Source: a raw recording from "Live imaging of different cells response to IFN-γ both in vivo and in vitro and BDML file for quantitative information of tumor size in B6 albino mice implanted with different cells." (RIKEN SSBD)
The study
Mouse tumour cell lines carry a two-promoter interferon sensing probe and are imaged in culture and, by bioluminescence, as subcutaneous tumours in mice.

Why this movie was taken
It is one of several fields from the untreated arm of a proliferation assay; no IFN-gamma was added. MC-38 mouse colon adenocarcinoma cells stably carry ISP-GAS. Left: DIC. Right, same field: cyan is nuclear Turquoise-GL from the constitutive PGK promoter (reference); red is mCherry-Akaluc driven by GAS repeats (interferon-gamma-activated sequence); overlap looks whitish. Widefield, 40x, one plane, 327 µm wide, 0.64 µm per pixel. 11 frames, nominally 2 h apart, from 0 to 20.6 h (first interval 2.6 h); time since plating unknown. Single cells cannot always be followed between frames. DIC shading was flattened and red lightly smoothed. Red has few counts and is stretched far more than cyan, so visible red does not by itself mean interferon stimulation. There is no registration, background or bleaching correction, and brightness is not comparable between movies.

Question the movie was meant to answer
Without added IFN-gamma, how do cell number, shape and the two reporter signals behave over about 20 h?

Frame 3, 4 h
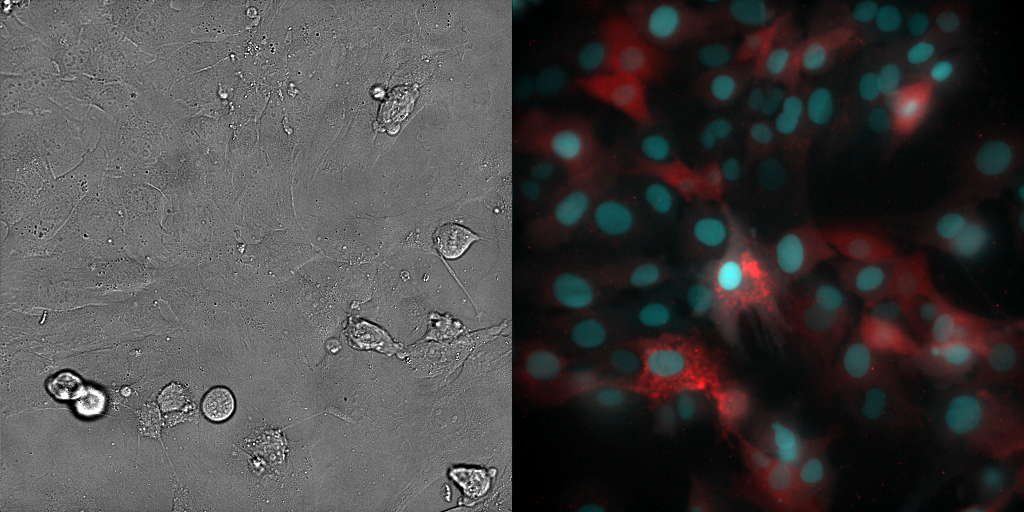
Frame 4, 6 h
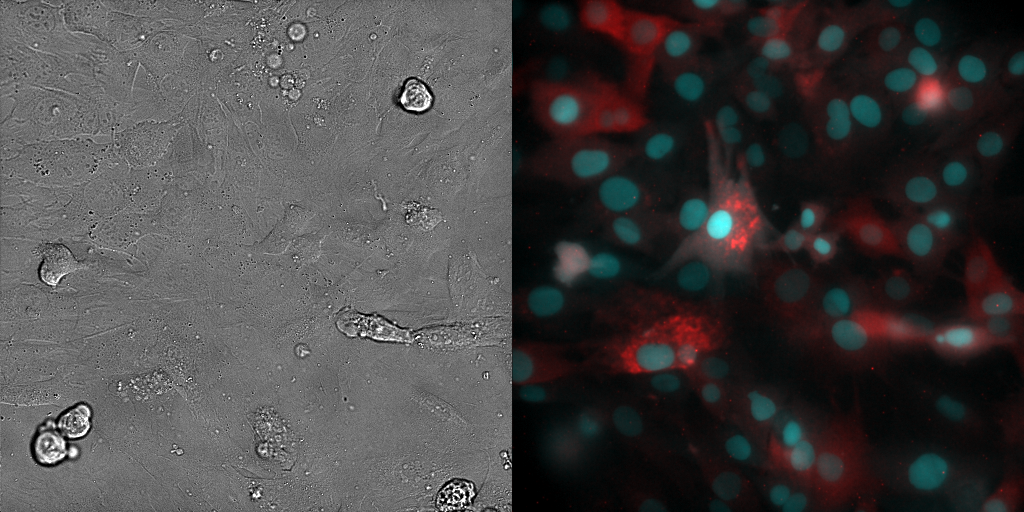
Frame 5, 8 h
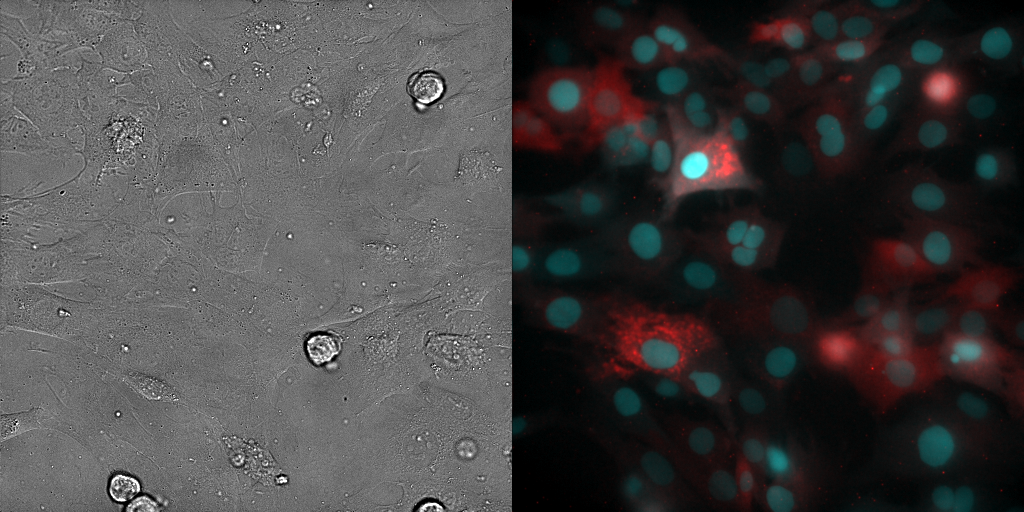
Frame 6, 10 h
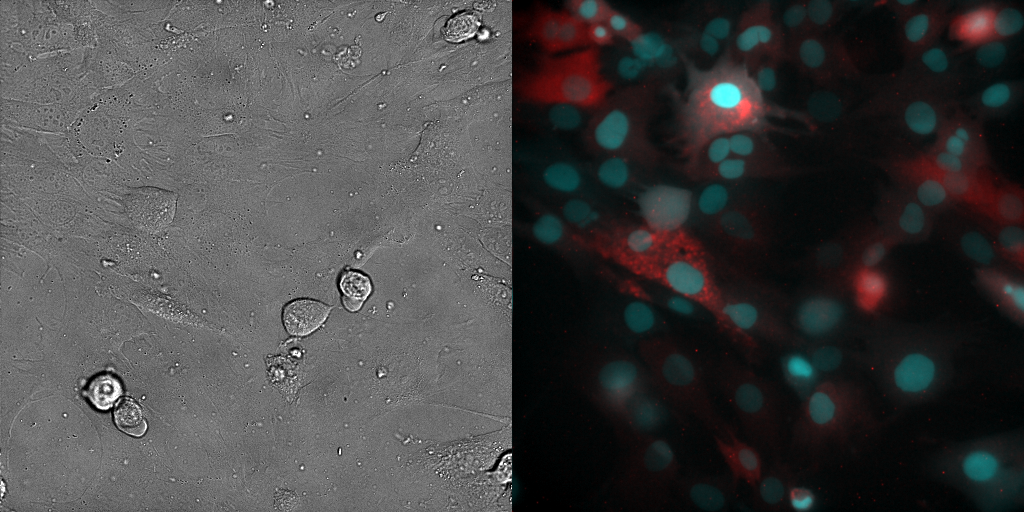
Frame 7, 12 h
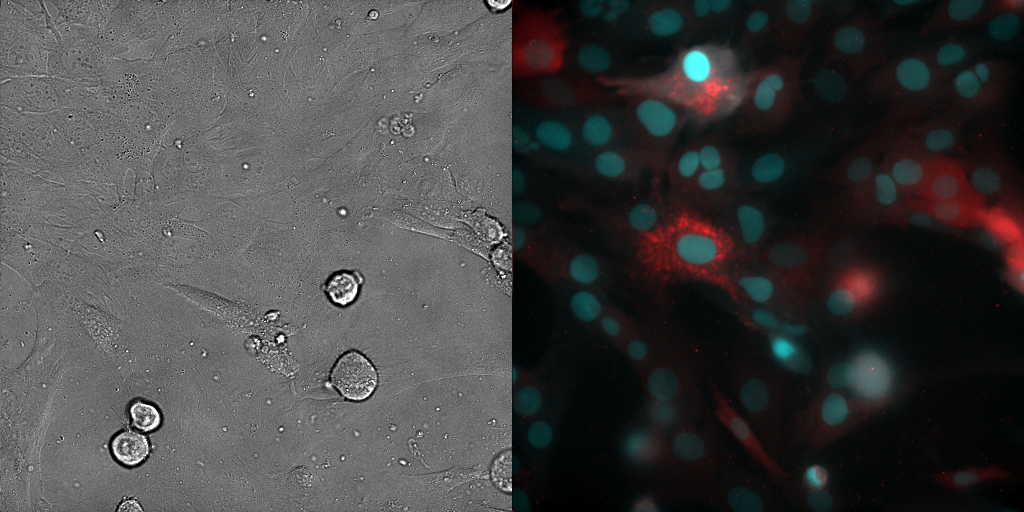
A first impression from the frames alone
One nucleus is replaced by three, which then stay together as a stable trinucleate unit for about 13 h. Seen: one large oval nucleus at 4 h; three smaller bodies in its place at 6 h; three similar nuclei packed in a triangle from 8 to 21 h while neighbours rearrange. The notes measured similar total Turquoise before and after. Inference: tripolar mitosis with failed cytokinesis or daughter refusion, followed by survival without arrest-like rounding or death. Alternatives are a normal division beside an unrelated nucleus, or three tightly touching cells. It is a rare traceable birth of a multinucleate tumour cell with no drug or cytokine.

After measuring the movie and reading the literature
One tumour nucleus becomes three that stay together
In one untreated mouse tumour cell, a single large nucleus is followed two hours later by three unequal bodies and then by three equal nuclei that stay packed together for 12 hours, most simply a three-way division that failed to separate, which is already known in cancer cell lines.

Cancer cells in culture sometimes divide more than two ways, and the daughters may fail to separate. This movie appears to hold one such event, in 1 of 3 fields examined, in MC-38 cells without added cytokine. The division machinery is invisible here: there is no spindle, DNA, centrosome or membrane marker, and frames are 2 h apart. The mechanism is therefore inferred.

What is seen is clear. At 4.6 h there is one large, bright nucleus. At 6.5 h three bodies occupy its place, in joined lobes of reporter-hazed cytoplasm. From 8.6 to 20.6 h, in 7 of 7 frames, three nuclei sit in a tight group while neighbours rearrange. Their intensity varies by 2-8% and area by 2-6%, against a median intensity variation of 24% for neighbouring triples; 11% of those triples are as equal, so equality counts only together with packing and persistence.

The frame at 6.5 h goes partly against the first reader. Two bodies are compact and bright; the third is larger and less than half as bright per pixel. Its nucleus-to-surround ratio is also lower, nearer that of interphase neighbours. It could be a bystander. Yet its lobe is joined to the others, its surround has similar cyan, and its total signal is 27% of the sum, so a flatter third sister fits. Total reporter does not decide: it dips by 18%, then ends 42% above the parent, and both accounts predict similar sums at 8.6 h. I give multipolar mitosis with failed cytokinesis or refusion about 60%, and a bystander that fused about 20%. Superposition in one widefield plane could affect the 6.5 h picture and the apparent single outline, but hardly three resolved nuclei over 12 h. Large unregistered movements leave some risk of mistaken identity.

Multinucleate-looking cells occur in 2 of 2 sister fields, by eye. In s32 a binucleate cell appears to be replaced between 10.6 and 12.6 h by one with at least four nuclei. A one-to-three birth was traced in 0 of 2. The multinucleate state therefore does not look rare in this culture. All fields are untreated, so interferon cannot be judged.

The source paper counts nuclei and, in the passages read, does not discuss this. The nearest known result is a live-imaged ovarian cancer cell that yields three nuclei without cytokinesis (PMC9957731). Spontaneous tripolar mitosis with cytokinesis failure (PMC13325660) and sibling fusion in HeLa (PMC4802345) are also known. What remains new is one example in MC-38.

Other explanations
1. Bipolar division beside a dim unrelated cell, followed by fusion or equalisation (about 20%). For: brightness, size and nucleus-to-surround ratio at frame 4. Total cyan cannot exclude it: 231 + 52 = 283, against 258 observed. Against: joined lobes, and a fusion is needed as well. Whether a matching dim cell existed in frame 3 could not be settled, because neighbour tracking was ambiguous.
2. Bipolar division with one split daughter nucleus, or slippage with fragmentation (about 8%). For: s32 has a trinucleate cell with one large and two small nuclei. Against: near-equal nuclei here.
3. Three separate, tightly apposed cells (about 7%). For: no membrane marker; one widefield plane. Against: equal concentration and constant packing for 12 h.
4. Mis-tracking between frames 3-5 (about 5%). For: large unregistered movement. Against: no second candidate seen.
5. Display or processing. No averaging or projection across time was used. One widefield plane can superimpose cells at different heights, which could affect the frame 4 appearance and the apparent single outline. It is unlikely to produce three resolved nuclei in 7 frames. Nuclear means are 0.16-0.39 of full scale, so not saturated.

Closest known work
Nearest: PMC9957731 (opened, passages). A live-imaged ovarian cancer cell goes through nuclear envelope breakdown and recovery and yields three nuclei without cytokinesis, later seven. Same outcome, with better markers; different species and tumour.
PMC13325660 (opened, passages): spontaneous multipolar mitosis in MCF10A at about 1-2%, mostly tripolar, 99.4% survival, with cytokinesis failure during or after it. Same drug-free route, different line.
PMC4802345 (opened, passages): HeLa; multipolar division 5.8% and cell fusion 5.0% of divisions, often between progeny of one progenitor. No nuclear-reporter trio.
PMC4891019 (opened, passages): multipolar division then fusion, but after chrysotile.
PMC6721694 (opened, passages): heat-induced multipolar divisions.
Left as new: only one example in the MC-38 line; no new mechanism.

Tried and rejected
Whole-field correlation gave inconsistent DIC and cyan shifts and was not used. The first segmentation merged nuclei and haze and was replaced by seeded half-maximum masks. Total cyan does not separate the main rivals. The reporter ring round the dim body is contaminated and gives mixed evidence: similar surround, lower nuclear ratio. The parent could not be traced reliably to frames 1-2; a close pair of nuclei in frame 2 may or may not be related. Integrated cyan of the s32 birth was unusable because masks merged with haze. Multinucleate cells in s32 and s34 were not counted systematically.

